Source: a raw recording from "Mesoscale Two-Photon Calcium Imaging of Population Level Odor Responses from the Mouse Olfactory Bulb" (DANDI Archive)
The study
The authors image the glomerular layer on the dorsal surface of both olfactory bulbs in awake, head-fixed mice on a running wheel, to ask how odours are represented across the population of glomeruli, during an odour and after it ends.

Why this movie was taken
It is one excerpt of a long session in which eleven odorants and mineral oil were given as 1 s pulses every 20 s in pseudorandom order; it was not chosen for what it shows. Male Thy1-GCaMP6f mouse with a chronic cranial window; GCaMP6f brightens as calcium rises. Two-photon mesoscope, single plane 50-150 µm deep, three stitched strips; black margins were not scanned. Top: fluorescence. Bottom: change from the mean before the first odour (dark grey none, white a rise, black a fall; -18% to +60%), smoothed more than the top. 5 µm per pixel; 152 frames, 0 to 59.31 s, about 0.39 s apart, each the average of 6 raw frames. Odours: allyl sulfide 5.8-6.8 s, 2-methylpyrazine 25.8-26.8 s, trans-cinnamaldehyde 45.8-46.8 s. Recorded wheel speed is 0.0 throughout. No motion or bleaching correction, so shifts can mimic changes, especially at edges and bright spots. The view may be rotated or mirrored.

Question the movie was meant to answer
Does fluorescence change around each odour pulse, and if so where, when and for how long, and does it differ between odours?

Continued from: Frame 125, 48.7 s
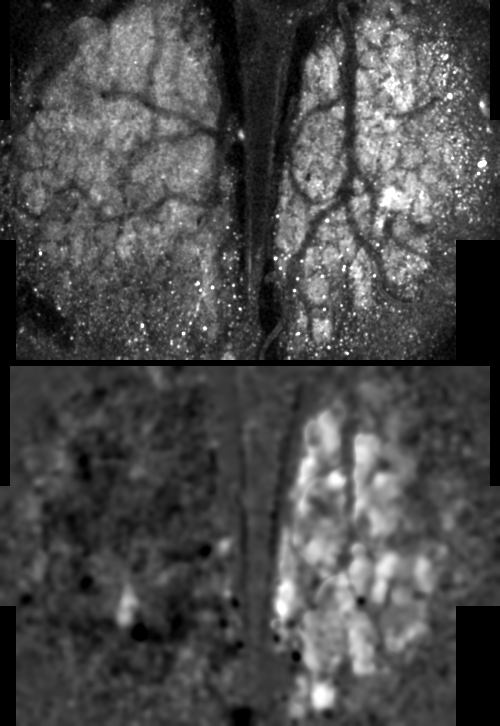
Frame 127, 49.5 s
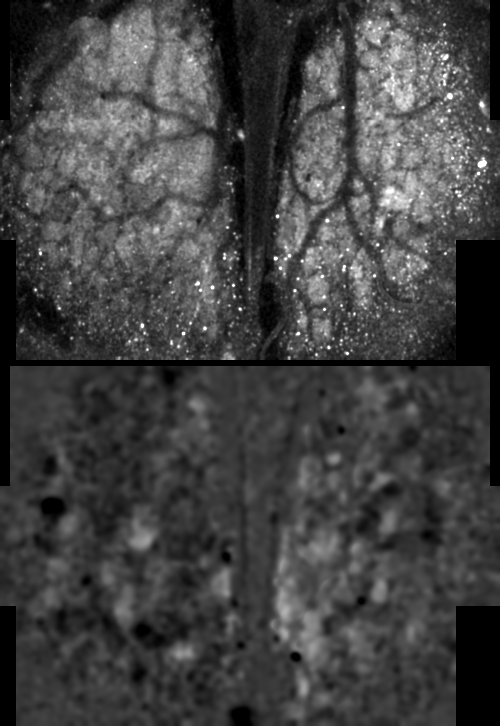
The forked-vessel bulb's output neurons have ended their second rise, about 2.7 s after trans-cinnamaldehyde stopped, so it was a roughly one-second episode rather than a lasting after-response. The decline was uneven. By 49.1 s a small glomerulus between the main vessel and midline had faded sharply and the patches beyond the fork had dimmed, while the midline edge stayed near its peak. By 49.5 s the bulb's average had fallen from 17% to about 4%, leaving a weak rise along the midline edge beside the fork and in one glomerulus near it.

This would fit tufts losing a shared inhalation-linked drive at slightly different times. The tissue kept its lateral position as they faded. Thin bright lines along the fork vessels ended with the same frame, so a small change of depth there remains possible, but it would not explain a decline across the whole bulb.

The opposite bulb, slightly dim on average at 48.7 s, is no brighter overall now; a few glomerulus-sized patches have reshuffled, probably through their own intermittent drive.

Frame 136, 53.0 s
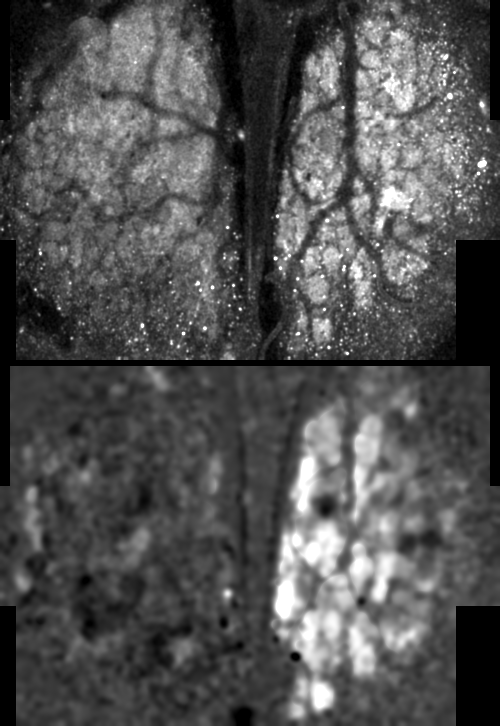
The forked-vessel bulb's output neurons passed through a widespread dip, then produced the movie's broadest strong calcium rise, with no odour present. At 50.3–50.7 s many glomerulus-sized patches around the fork and across the vessel fell below baseline, and the raw clusters dimmed, while the elongated glomerulus beside the main vessel, far from the fork, brightened on its own. The dips largely cleared by 51.8 s. A broad rise appeared by 52.2 s, with that elongated glomerulus leading, and at 53.0 s, 6.2 s after trans-cinnamaldehyde, the bulb averages 28% above baseline and many glomeruli exceed the display ceiling.

A breathing pause that withdrew sensory drive, then a strong inhalation, could explain this sequence; inhibition could also cause the dip. The tissue stays in place and the vessels gain only about a third as much as the neuropil, so neither phase is displacement. The round glomerulus between midline and main vessel darkens amid bright neighbours, as in the 45.6 s rise, perhaps through lateral inhibition.

The opposite bulb stays mostly flat. Exceeding the ceiling, part of my 46.3 s argument, therefore does not mark an odour response; timing and selective pattern remain better evidence.

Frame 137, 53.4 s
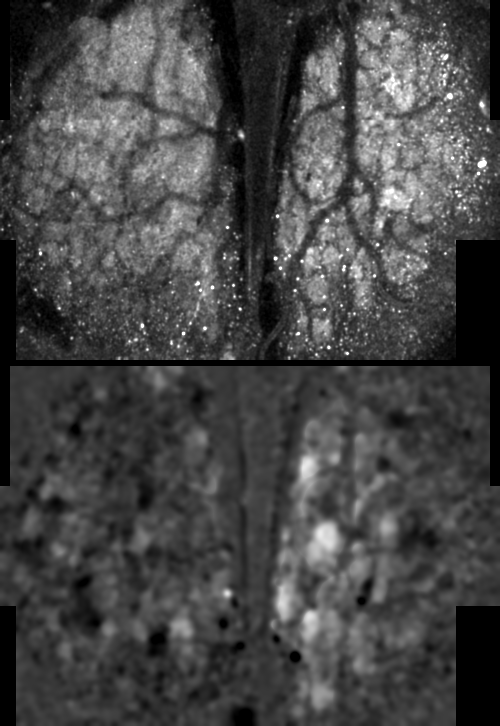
The forked-vessel bulb's output neurons have lost most of their shared calcium rise within one frame, from 28% to about 10% on average, so this odour-free episode again looks like a brief volley, probably one strong inhalation. The tufts along the main vessel and beyond the fork fell to weakly raised levels, and the clusters across the vessel dimmed in raw fluorescence too.

The decline is uneven. A glomerulus between the midline and main vessel, just before the fork, stays strongly raised, as does a smaller one between the fork and the midline, along with two patches at the midline edge. They may have received longer drive, or simply peaked higher, since clipping hid the peaks.

The round glomerulus that darkened amid active neighbours has moved back toward baseline as they quietened. With the tissue in the same place, that fits lateral inhibition lifting, though a pause in its own drive would look the same. Small sharp dark spots near bright points were already present before this volley and do not follow it. The opposite bulb shows only weak patches and dips.

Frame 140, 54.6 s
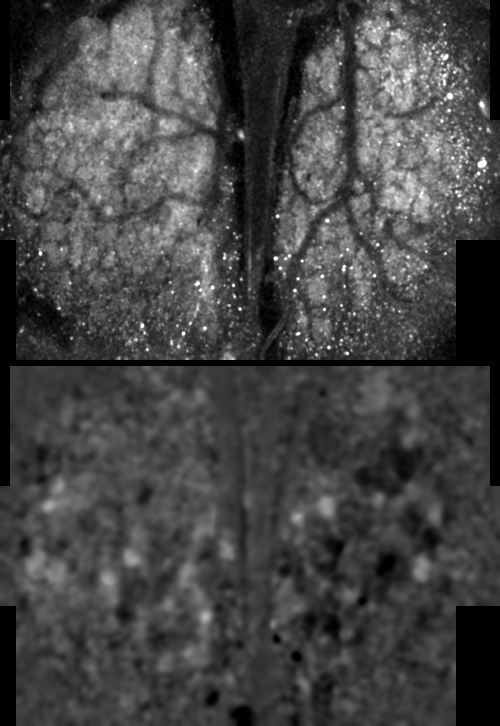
The forked-vessel bulb's output neurons have finished their volley and moved into a patchy dip, with no odour present. The glomeruli still raised at 53.4 s were only faint by 53.8 s, so they outlasted their neighbours by less than half a second. By 54.2 s patches around the fork and across the main vessel had dropped below baseline, and many remain low at 54.6 s.

A dip also followed the 48.3–49.1 s rise, so excitation may recruit periglomerular or granule-cell inhibition, or breathing-linked drive may lapse after a strong inhalation. The tissue has not shifted, so the cluster across the vessel beside the fork, dark on its midline side and bright laterally, probably holds neighbouring glomeruli in different states. The opposite bulb meanwhile brightens weakly and diffusely, averaging about 5%, while the forked-vessel bulb is near or below baseline, which suggests independent activity there.

A small patch between midline and main vessel is now raised. It is the round glomerulus that was dark at the peak of the volley, so its tufts are active when their neighbours are quiet, as expected if it was inhibited or follows its own drive.

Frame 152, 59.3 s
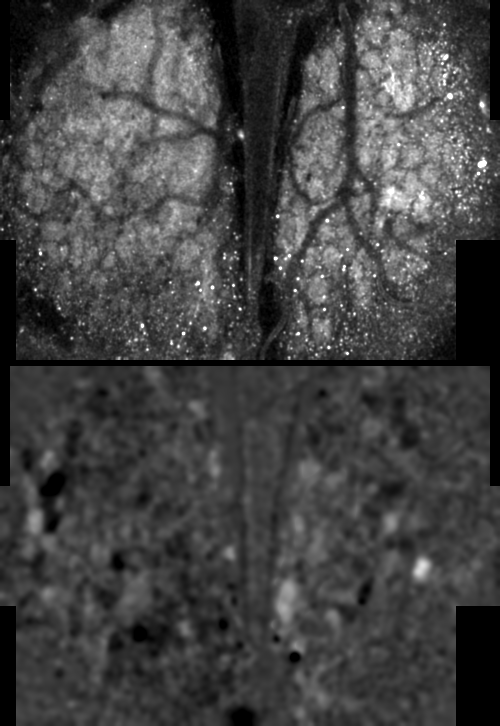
The forked-vessel bulb's output neurons have come out of their dip and end the movie in mixed focal and weakly shared activity, 12.5 s after trans-cinnamaldehyde, with no sign of a sustained after-response. Low patches lasted through 55.8 s, when the round glomerulus between midline and main vessel flared alone. A weak rise of 5–7% then spread through both bulbs at 56.2–57.3 s, probably as ongoing sensory drive returned. A broader rise of about 9% passed through the forked-vessel bulb at 58.9 s.

The elongated glomerulus near the midline, far from the fork, flared at 57.0–58.1 s, also in raw fluorescence, and was gone by 58.5 s. It has lit and faded the same way at intervals through the movie while the tissue stayed in place, so its tufts can apparently fire alone. At 59.3 s the lateral part of the cluster beside the fork brightens. The opposite bulb has dimmed, and its lateral glomeruli are again mixed, bright ones beside dark ones.

Overall, trans-cinnamaldehyde gives the best-supported odour response, 2-methylpyrazine a possible one, and allyl sulfide a probable one in a single midline-edge glomerulus with an uncertain broad rise. Repeated trials with breathing recorded would be needed to establish differences between odours.

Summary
Sensory axons sharing a receptor converge on glomeruli, where they excite mitral and tufted cell tufts, the likely main source of this signal; local interneurons adjust the drive. The forked-vessel bulb's output neurons alternated between near quiet, isolated glomerular flares and broad calcium rises. During allyl sulfide one midline-edge glomerulus lit at 6.3–7.1 s, before a broad rise at 7.5 s; patches also brightened at 26.3 s, during 2-methylpyrazine. Both broad rises ended within about a second. Trans-cinnamaldehyde recruited the clearest set of discrete glomeruli at 46.3 s, and these faded unevenly by 47.9 s. Broad rises, the largest as strong on average as that response, came without odour around 9.8, 12.2, 18.9–19.6, 35.7, 38.9, 45.6, 48.3–49.1, 52.2–53.4 and 58.9 s. Strong inhalations or sniff bursts probably drove them, since sniff bursts raise the whole bulb's signal even in clean air (PMC3610170), although breathing was not recorded. The tissue stayed within about a micrometre in the plane, so sideways movement does not explain the rises or dips; a small depth change near the fork and midline is not excluded. Dips preceded or followed some rises. The opposite bulb showed small flares and weak diffuse changes, but no clear odour response.

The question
Partly. Fluorescence changes around all three pulses, mainly in the forked-vessel bulb. Trans-cinnamaldehyde gives the best case: glomeruli beside the main vessel, around the fork and laterally rise at 46.3 s, some persist at 47.1 s, and all are near baseline by 47.9 s. About a third of that bulb's active glomeruli then exceed anything they do without odour, and the pattern differs from that of the volleys before it. For allyl sulfide, a single midline-edge glomerulus rises by 40–57% from 6.3 to 7.1 s while its bulb is quiet, a probable response; it also joins the other two odours and several volleys, so it is not selective. The broad 7.5 s rise is uncertain because it peaked after the pulse and resembles odour-free volleys, though in another mouse allyl sulfide also evoked glomerular rises that peaked just after the pulse, and mineral oil evoked none. The 2-methylpyrazine rise (26.3–27.1 s) is possible, but began weakly just before the pulse. Each odour came once. No sustained after-response is shown; the 48.3–49.1 s rise could include a brief delayed one. Display clipping limits comparisons.

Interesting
First, broad odour-free rises were nearly confined to one bulb. Unequal nasal airflow could drive one side's airflow-sensitive sensory neurons, and plugging a nostril is known to lower glomerular activity on that side (PMC13116878), but imaging depth could also create the asymmetry. In another mouse of this dataset such rises reached both bulbs together. I am confident of the one-sidedness here and unsure of its cause. Recording airflow in each nostril, blocking one, and imaging several depths would test it.

Second, single glomeruli flared alone and repeatedly: an elongated one (20.4, 50.7, 57.0–58.1 s) and a round one (12.6, 16.1, 32.2, 55.8 s) in the forked-vessel bulb, and one in the opposite bulb (7.9, 31.4, 35.0 s), with a neighbour of it at 45.6 s. Each probably has its own intermittent drive. I am fairly confident, because neighbours vary independently and the tissue does not move. Paired sensory-axon imaging would show whether the drive arrives from the nose.

Third, patchy dips preceded the 18.9 s rise and followed the 48.3–49.1 and 53.0 s rises, and the round glomerulus fell below baseline at 9.8, 45.6 and 53.0 s while its neighbours rose. Recruited inhibition or a breathing pause could explain these. My confidence in the dips is moderate and in their cause low. Aligning dips to breathing and silencing periglomerular or granule cells would separate these explanations.

